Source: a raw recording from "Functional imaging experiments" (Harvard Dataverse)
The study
The authors use two-photon imaging of one mushroom body output neuron type per fly (MBON03, MBON04 or MBON22) in 27 tethered Drosophila, each in five 5-minute trials labelled alone, before, during, after-1h and after-2h. File labels suggest single-housed flies, group-housed flies, and single-housed flies never given a second fly.

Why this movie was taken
It is one routine recording of many, not chosen for its content. This head-fixed adult female on an air-supported ball is inferred to be single-housed and never given a second fly, so although labelled "during" she is alone (epoch 3 of 5, about 14 min after epoch 1 began). No timed stimulus; walking is not shown. MBON04 neurites express GCaMP6s and tdTomato. Three panels show one field: top, GCaMP6s (green, calcium); middle, GCaMP6s dF/F, black (0 or less) to pale yellow (2 or more), F0 being each pixel's 20th percentile; bottom, tdTomato (magenta, calcium-insensitive). Single plane, 0.311 µm/pixel, orientation unknown; 300 frames 1.00 s apart, each a mean of 8 raw frames, aligned on tdTomato and smoothed. Focal drift, deformation and bleaching are uncorrected; changes shared with tdTomato may not be calcium. The authors excluded the first minute because laser onset appeared to affect fluorescence.

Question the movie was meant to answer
Does calcium in MBON04 neurites change over five minutes in a fly left alone, and if so where and when?

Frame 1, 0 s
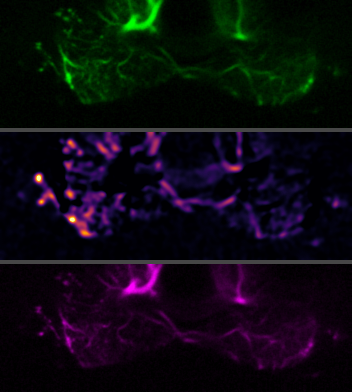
MBON04 is a mushroom body output neuron, known from other work as the glutamatergic β'2mp-bilateral type, with one cell per hemisphere. Its dendrites pool input from many Kenyon cells, whose synapses onto it are tuned by dopamine, and its axons carry the result to neuropils around the lobes, so its activity can bias approach or avoidance. When the neuron depolarises, voltage-gated channels admit calcium, which GCaMP6s reports over about a second or more; tdTomato shows where the neurites lie. With this fly alone, the recording tests spontaneous or internally driven activity, not a social response.

Here the neurons spread fine, beaded arbors on both sides, linked by thin neurites crossing between them, with thicker trunks nearby; which branches are axonal cannot be settled from one plane. The GCaMP6s dF/F is already above baseline, strongest in outlying varicosities and the lateral edge of one arbor, moderate in the crossing neurites and weaker in the opposite arbor. That could be real calcium, but probably not calcium alone: high values abut zeros within the same arbor, as a small focal offset would produce, and this is laser onset, before bleaching has lowered the signal. I would not yet call the neurons active.

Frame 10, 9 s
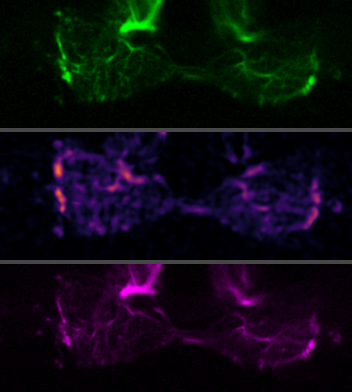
The brain most likely moved relative to the imaging plane, first slowly and then abruptly, but MBON04 calcium may also have changed. After a high start over the first 2-3 s, GCaMP6s dF/F falls in the outlying varicosities and crossing neurites. In the varicosities tdTomato falls by more than a third by 8 s, so relaxing tissue probably carried them out of focus, which supports the earlier suspicion of a focal offset. In the crossing neurites GCaMP6s falls by about a fifth from its peak while tdTomato stays level, so decaying calcium or a laser-onset effect is the better explanation there.

Between 8 and 9 s, different neurites come into view: a forked branch beneath the thick trunk, and segments along the lateral margins of both arbors. tdTomato brightens by about a third in the same forked branch, which calcium cannot do. A muscle contraction or postural shift by the fly could cause such a jump, but behaviour is not shown. The weaker rise spread through both arbors at 9 s is not matched in their tdTomato, so it probably includes real bilateral calcium entry. Movement and brain-wide neural activity often coincide in flies (PMC10168698), although this is still the laser-onset minute.

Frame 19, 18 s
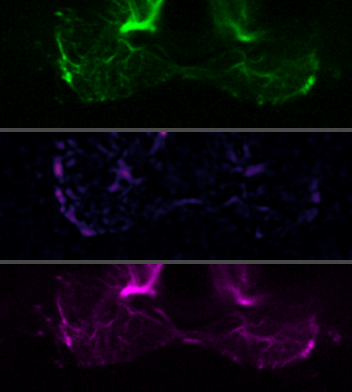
MBON04 probably carries a real, bilateral calcium rise here, laid over repeated shifts of the brain through the imaging plane. The shifts are plain: GCaMP6s dF/F in the forked branch and both lateral margins peaks at 11 s, weakens at 12 s, peaks again at 15-16 s and drops to about a quarter by 18 s, most of it in the last second. tdTomato brightens and dims in the same branches each time, and at 18 s both markers show a changed arbor outline. Recurrent muscle contractions or posture changes are a plausible cause.

The arbors behave differently. At 10-11 s the fine branches of both arbors and the crossing neurites carry 20-30% more GCaMP6s than the tdTomato-defined depth predicts. By 16 s, with the branches back at much the same depth, most of that excess has gone, and none is left at 18 s. A shared rise that fades over about 6 s, with tdTomato nearly flat, fits modest depolarisation of the bilateral neurons decaying at GCaMP6s speed. Because this is the first minute, a laser-evoked response or laser-onset fading remains possible.

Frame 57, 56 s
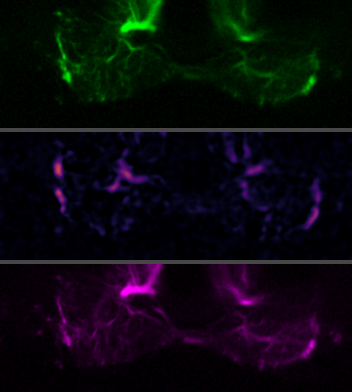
The brain lurches to the opposite end of its depth range and stays there for about 5 s, so MBON04 is not falling silent. At 19 s GCaMP6s dF/F vanishes from the forked branch and both lateral margins within a second, and until 23 s a broad arc appears between the two trunks, with the outlying varicosities. tdTomato halves in the forked branch and brightens in the arc and varicosities, which calcium cannot do. The arc depth returns for a single second at 29 s. Between and after these excursions the forked branch and margins come back, strongest at 54 s and fading by 56 s, again with tdTomato. This opposition could mimic compartmental calcium signalling, but the shared change argues against it.

A different event starts at 45 s. Within a second GCaMP6s rises through both arbors and the crossing neurites, about 7-11% above what the tdTomato-defined depth predicts, while tdTomato in the arbors stays almost level. The excess survives movement to the varicosity depth at 46-47 s, fades first in one arbor and is nearly gone by 56 s. A modest bilateral depolarisation is the simplest explanation, though a small unmodelled tissue deformation remains possible. Sustained activity in this solitary fly is not shown.

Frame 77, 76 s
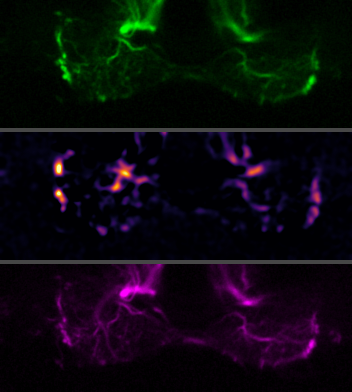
The MBON04 arbors keep moving between the same depths, and this explains most of the GCaMP6s signal. The forked branch and lateral margins weaken by 59 s, return strongly at 62-64 s, fade by 66 s and largely vanish at 69 s, when part of one outer margin and a faint arc between the trunks remain. They are back by 72-73 s and strong at 76 s, much as at 64 s. tdTomato changes with them: at 76 s it reveals curved branches beneath the thick trunk that were faint at 56 s, and the trunk's end looks different. Because the swings continue beyond the first minute, laser onset is unlikely to drive them; recurrent body or gut movements are plausible.

The 76 s peak needs no calcium: tdTomato in the forked branch and both lateral margins gains about as much as GCaMP6s. The fine branches and crossing neurites instead sit about 5-15% below the GCaMP6s level that their depth predicts from 66 s onward, on both sides, so calcium in the arbors is probably at one of its lower levels.

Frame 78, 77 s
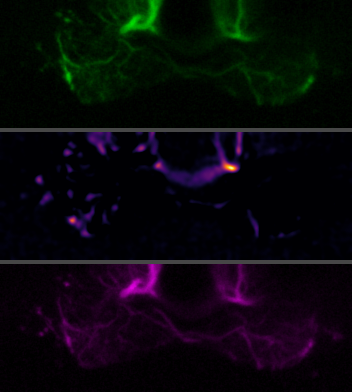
The fly's brain probably lurches within one second, carrying MBON04 back to the arc depth seen at 19-23 and 29 s, so this is unlikely to be a burst of firing. GCaMP6s dF/F vanishes from the forked branch and most of both lateral margins, while the broad arc reappears between the two trunks, brightest where it meets them. tdTomato changes just as abruptly: it falls by about half in the forked branch, the trunks take on new shapes, the crossing neurite becomes nearly continuous and a descending branch sharpens in one arbor. Calcium can do none of that, and GCaMP6s rarely clears this completely in a second.

The arc is probably a commissural bundle joining the hemispheres, fitting this bilateral neuron. Only a faint haze marks it, but it brightens in both markers together, so displacement accounts for it; dF/F exaggerates it because that region is usually nearly dark. A sudden muscle contraction is a plausible cause: twitching of head muscles and proboscis extension are known sources of brain movement in such preparations (PMC12648594).

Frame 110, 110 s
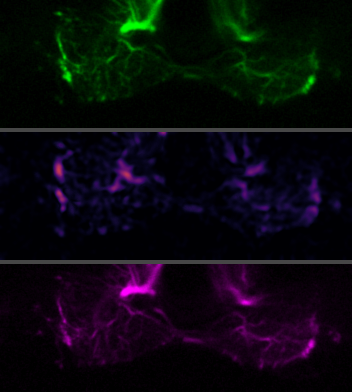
The brain still slides back and forth through the imaging plane, and MBON04 adds a brief calcium candidate on top. The arc lasts until 78 s and has gone by 79 s. By 88 s the outlying varicosities and crossing neurites dominate, strengthening into the 90s as the arc faintly returns; they dip at 100 s, recover at 101 s and weaken by 105 s, and at 110 s the forked branch and both lateral margins are back. tdTomato changes in step: the trunk ends reshape, and fine branches beneath one trunk sharpen at 82 and 110 s. The arc's gradual return beside the same neurites shows that its depth is one end of a continuous range. The slow build-up suggests gentle deformation, perhaps from posture or gut, as well as abrupt jerks.

At 84-86 s GCaMP6s rises through both arbors and the crossing neurites, most in the arbor bearing the varicosities, to about 9-15% above what depth predicts at 85 s. tdTomato shows no matching gain, and the excess is mostly gone by 88 s. A modest bilateral depolarisation fits its size and duration; a small deformation remains possible. The fainter rise at 110 s, about 5% above prediction, is too small to call.

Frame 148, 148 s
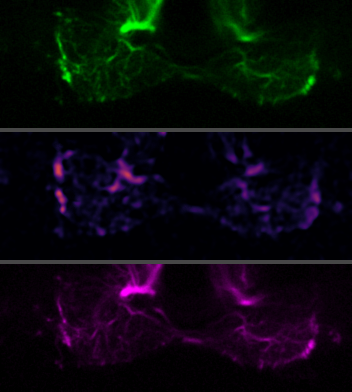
The brain still carries MBON04 through the imaging plane, but the end of this interval gives a hint of real calcium. The forked branch flashes up at 114-115 s and has largely left GCaMP6s dF/F by 116 s, and by 123 s the pattern favours the outlying varicosities, one arbor's outer edge and the crossing neurites. By 129 s the forked branch and lateral margins return, with a peak near 135 s. tdTomato reshapes the same branches, and the trunk end looks hooked at 135 s, so that peak probably reflects a further depth excursion.

From 142 to 148 s, the main branches keep nearly the same layout, yet a weak GCaMP6s rise spreads through both arbors and the crossing neurites, beginning below the level that depth predicts and ending about 5-8% above it. tdTomato gains a little, too little to account for this. A modest bilateral depolarisation could do this, perhaps through shared Kenyon cell input. A small depth change could also contribute, so I would call it a candidate only.

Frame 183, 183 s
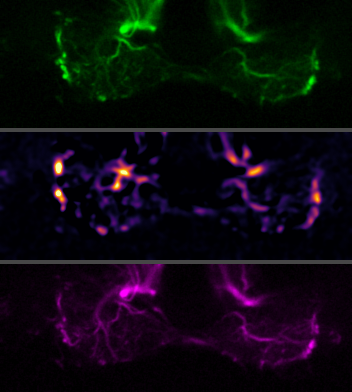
The brain keeps carrying MBON04 back and forth through the imaging plane, and the strong peaks near 158, 174 and 183 s are better explained by this than by bursts of firing. GCaMP6s dF/F in the forked branch and both lateral margins dips at 154 s, peaks at 157-159 s, falls close to baseline by 171 s, jumps to a peak at 174 s, dips at 177-179 s and is strong again at 180-183 s. tdTomato rises and falls with it, the trunk end curls at the peaks, and at 183 s a curved branch emerges beneath it. That branch has only a weak GCaMP6s counterpart, so its appearance reports anatomy rather than calcium.

The moment at 163 s is more interesting. The forked branch is already fading as the tissue slides away, yet GCaMP6s rises through both arbors and the crossing neurites, about 8-15% above what depth predicts and strongest in the arbor bearing the varicosities, while tdTomato there does not gain. The excess is smaller at 164 s and gone by 166 s. A brief, modest bilateral depolarisation could produce it, though a small focal difference remains possible.

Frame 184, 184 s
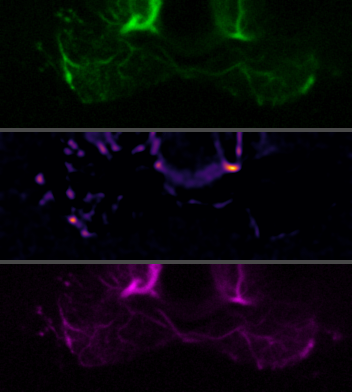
The brain probably snaps from one extreme of its depth range to the other within a second, repeating the lurches at 19, 29 and 77 s, so MBON04 is not simply falling silent. GCaMP6s dF/F leaves the forked branch and most of the lateral margins, while the broad arc returns between the trunks, brightest where it meets one of them. tdTomato agrees: it loses more than half its brightness in the forked branch, both trunk ends reshape, the curved branch beneath one trunk disappears and the crossing neurite becomes nearly continuous.

The lurches at 19, 77 and 184 s follow several seconds at the forked-branch depth, hinting at a stereotyped movement: slow displacement, then fast release. Proboscis, swallowing or other head muscles could do this, but none is visible. The arc's return in the same place supports a real structure at that depth rather than a calcium wave.

The arbor near the brighter arc end stays partly in view yet sits mostly near baseline, so there is no sign of a bilateral calcium rise now.

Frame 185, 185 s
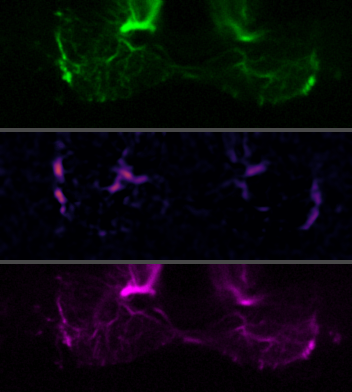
The brain probably rebounds within one second, bringing MBON04's forked branch back into the imaging plane, so this is unlikely to be a sudden burst of calcium. GCaMP6s dF/F returns to that branch and to both lateral margins, while the arc between the trunks disappears. tdTomato shows the same exchange: the forked branch sharpens, both trunk ends reshape and the crossing neurite breaks into fragments. The thick trunk now ends in a flat bar rather than the curl seen at 183 s, so the tissue has probably recoiled only part of the way.

The excursion to the arc depth therefore lasted only about 1-2 s, which suggests a brief muscle twitch. This corrects my 184 s idea of slow displacement followed by fast release, because the return is fast too.

Most fine branches in both arbors stay near baseline, giving no sign that a widespread depolarisation accompanied the jerk, although a small calcium change could be hidden.

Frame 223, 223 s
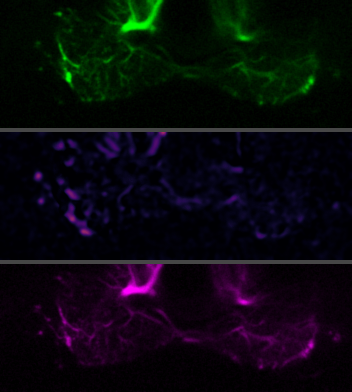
The brain still slides MBON04 through the imaging plane, and this accounts for nearly all of the signal. By 191 s the outlying varicosities, one arbor's lower outer edge and the crossing neurites have replaced the forked branch in GCaMP6s dF/F. They persist at 198 and 204 s with a faint arc between the trunks, so the brain can also rest near that depth, and brief twitches alone do not explain the movement. Part of the haze at 204 s is stray light, since both markers brighten outside the neurites too.

At 210 s the forked branch and both lateral margins return, and at 214-216 s they reach their strongest in this interval. tdTomato rises with them, by over a tenth in the forked branch between 185 and 210 s and further by 215 s, so the stronger dF/F reports a deeper excursion rather than firing. By 217 s the pattern is weak and mixed, and at 223 s the varicosities dominate again, with weaker crossing neurites than at 204 s.

Only two one-second rises, at 207 and 220 s, lift both arbors and the crossing neurites together, by about 7-11% beyond what depth predicts. They may be small bilateral depolarisations, but each falls within a second during movement, so confidence is low. No sustained rise is evident.

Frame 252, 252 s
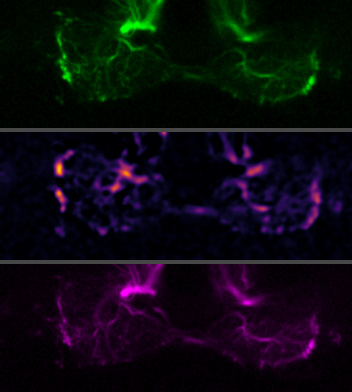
MBON04 gives its clearest calcium candidate since the first minute here, at 240-244 s, while the brain continues to move through its depth range. GCaMP6s dF/F returns to the forked branch and both lateral margins by 228 s, strengthens by 233 s and persists at 237 s, with tdTomato, so the tissue can also rest near this depth. At 240 s the fine branches of both arbors and the crossing neurites rise as well. From 242 to 244 s tdTomato holds almost the same layout and brightness, yet GCaMP6s climbs within a second to about 13-17% above the level that depth predicts at 243 s, in both arbors and the crossing neurites, then fades over the next 2 s. A modest bilateral depolarisation, perhaps from shared Kenyon cell drive, fits this better than displacement. By 247 s the varicosities, one outer edge and the crossing neurites have returned, nearly restoring the 223 s pattern.

At 252 s the forked branch is back, now with the crossing neurites and fine branches of both arbors, which stayed weaker at 233 and 237 s. tdTomato reveals curved branches beside the fork, so much of this is anatomical, but an excess of about 5-7% remains and modest calcium entry may add to the displacement. Sustained activity remains unproven.

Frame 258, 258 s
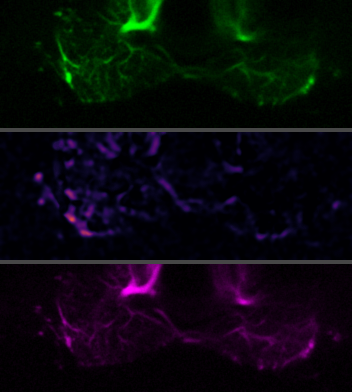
The brain carries MBON04 part of the way from the forked-branch depth and back, then on to another depth, and this explains most of what changes. GCaMP6s dF/F is strongest at 253 s in the forked branch and lateral margins, drops sharply at 254 s and partly recovers at 255 s. tdTomato makes the same dip and recovery: the forked branch loses about a sixth of its brightness at 254 s and regains part of it. So the steep drop is a movement of the tissue, not calcium falling and rebounding, which would be fast for GCaMP6s.

What does not follow the dip is a small, steadier excess. Both arbors and the crossing neurites stay about 5-8% above the GCaMP6s level that depth predicts at 253 and 254 s, fading by 255-256 s. This may be the tail of a modest bilateral depolarisation, but it is small.

From 256 s the tissue slides away, gradually and then faster. By 258 s the forked branch has given way to one arbor's lower outer edge, outlying varicosities and a strand leading to the crossing neurites. tdTomato reshapes the trunk end and shows the same strand, so this later change is mainly movement, not calcium shifting between compartments.

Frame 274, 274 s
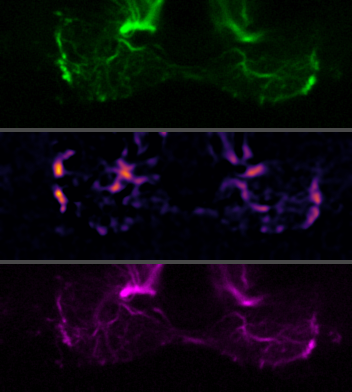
The brain probably rests near one depth from 258 to 271 s, which gives a fairer look at MBON04 calcium, and only a small rise appears. tdTomato keeps almost the same branches and trunk shape. By 261 s a faint GCaMP6s dF/F haze spans both arbors and the crossing neurites strengthen. The haze lingers at 263 s and has mostly faded by 266 s. A weak bilateral depolarisation could do this over a few seconds, but a slight focal drift could too. At 269 s the outlying varicosities and lower outer edge brighten again without the haze, then weaken by 271 s, so they need not follow the rest of the arbor.

By 274 s the forked branch, both lateral margins and a curved branch in the opposite arbor dominate. tdTomato reshapes both trunk ends and sharpens that curved branch, so displacement explains most of this. The crossing neurites are near baseline, unlike at 253 s, which modestly supports a calcium contribution then, if the depths were similar.

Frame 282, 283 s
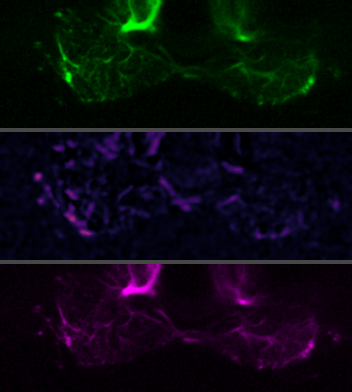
The brain probably carries MBON04 from the forked-branch depth toward the varicosity depth in two steps, with a weak candidate calcium rise between them. GCaMP6s dF/F strengthens slightly at 275 s in the forked branch and lateral margins, then is close to baseline by 277 s. tdTomato reshapes the trunk end and loses the curved branch in the opposite arbor over the same 2 s, so fast displacement explains the drop better than firing stopping.

By 279-280 s a faint GCaMP6s rise spans both arbors, clearer in the one bearing the varicosities, and strengthens in the crossing neurites, lingering at 281-282 s. tdTomato keeps nearly the same branches from 277 to 281 s, so a modest depolarisation is possible, much like the haze at 261-263 s. However, in the opposite arbor it is no larger than depth predicts, so the bilateral part is weak.

By 283 s the forked branch has gone and one arbor's lower outer edge, the varicosities and crossing neurites dominate, as expected from further sliding. The faint haze between the trunks at 283 s comes partly from stray light, since both markers brighten everywhere at that moment.

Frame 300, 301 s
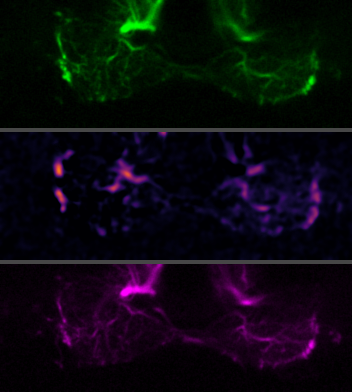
The brain carries MBON04 through its depth range to the end of the recording, without a convincing calcium event in this interval. By 286 s, and still at 289 s, the forked branch and lateral margins have returned in GCaMP6s dF/F, with the crossing neurites and a faint haze across both arbors. The haze is mostly not calcium: both markers brighten over the whole field from 283 to 292 s, even outside the neurites, as stray light would do, and once this is allowed for the arbors sit where their depth predicts. At 298 s the forked branch is dimmer in tdTomato as well, so the weaker arbors then reflect a different depth and the lost background.

At 292 s the arc faintly returns and the opposite arbor falls to baseline as tdTomato also dims there, so displacement explains this better than silencing. By 295 s the varicosity pattern of 283 s is largely back. At 301 s the forked branch and both margins are strong, but tdTomato reshapes the opposite trunk and sharpens its curved branch, and the crossing neurites stay near baseline, again favouring movement.

Across the five minutes, this solitary fly shows no sustained MBON04 calcium change. It does show brief, modest GCaMP6s rises shared by both arbors and the crossing neurites that tdTomato does not explain, clearest at 9-14, 45-53, 84-86, 163 and 240-244 s.

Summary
MBON04 pools Kenyon cell input, weighted by dopamine-tuned synapses, and its output can bias approach or avoidance, as known from other work. Depolarisation admits calcium, which raises GCaMP6s; tdTomato reports neurite position. In this solitary fly, probable brain movement dominated the record: the two largest patterns of change in GCaMP6s were almost identical in tdTomato. The forked branch and lateral margins, seen at one depth, alternated with the varicosities and then an arc between the trunks, seen at the other, through slow drifts, rests (258-271 s) and lurches to the arc depth at 19-23, 29, 77-78 and 184 s. Muscle, posture or gut movements are plausible causes, but none is visible. Beneath this, GCaMP6s rose and fell modestly in the fine branches of both arbors and the crossing neurites together, beyond what tdTomato explains: clearest at 9-14, 45-53, 84-86, 163 and 240-244 s. This probably reflects brief bilateral depolarisation, perhaps from shared Kenyon cell drive. No sustained rise appeared.

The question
Yes, probably, but modestly and briefly. The large GCaMP6s changes in the forked branch, margins, varicosities and arc accompany tdTomato changes and are not evidence of compartmental firing; the drop and rebound at 253-255 s is of this kind. Once depth is estimated from tdTomato, a smaller signal remains: after the first minute, GCaMP6s in the arbors and crossing neurites still fluctuates by about 5%, against about 1.5% for tdTomato, and the two arbors vary together in GCaMP6s (correlation 0.6) but not in tdTomato (0.1). The thick trunks show much less. The best single event outside the laser-onset minute is 243 s, about 15% in both arbors and the crossing neurites while tdTomato stayed still. The rise at 9-14 s was larger, 20-30%, but may be laser-related. Levels were lowest on both sides at 66-76 s. Averaged over 30 s, levels end near where they were mid-recording. Unmodelled deformation could still account for part of this, and the place of origin within the neuron cannot be resolved.

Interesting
First, the tissue lurched to the arc depth at 19, 29, 77 and 184 s, three times after several seconds of displacement the other way, and stayed there from 1 to 5 s. This may be a stereotyped muscle action, such as swallowing or proboscis extension, a known source of brain movement (PMC12648594). I am confident of movement, unsure of its cause. Filming the proboscis and legs during volumetric imaging would test it.

Second, a curved branch beneath one trunk is clear in tdTomato at 76 and 183 s, but its GCaMP6s-to-tdTomato ratio is about half that of the forked branch. It could have low resting calcium, unequal reporter distribution, or belong to another labelled cell. The mismatch is clear, its meaning is not. Single-cell labelling, anti-GFP staining and calcium saturation would separate these.

Third, the small rises are shared across hemispheres, and this fly's preceding recording shows the same bilateral GCaMP6s fluctuation (correlation 0.8). That could mean shared input to the paired neurons, or the bilateral arbors of each cell overlapping. Confidence is moderate that they are calcium, low about the source. They did not track the speed of brain movement. Fast volumetric imaging with a calcium-insensitive green control would exclude motion; silencing Kenyon cells would then test the source.

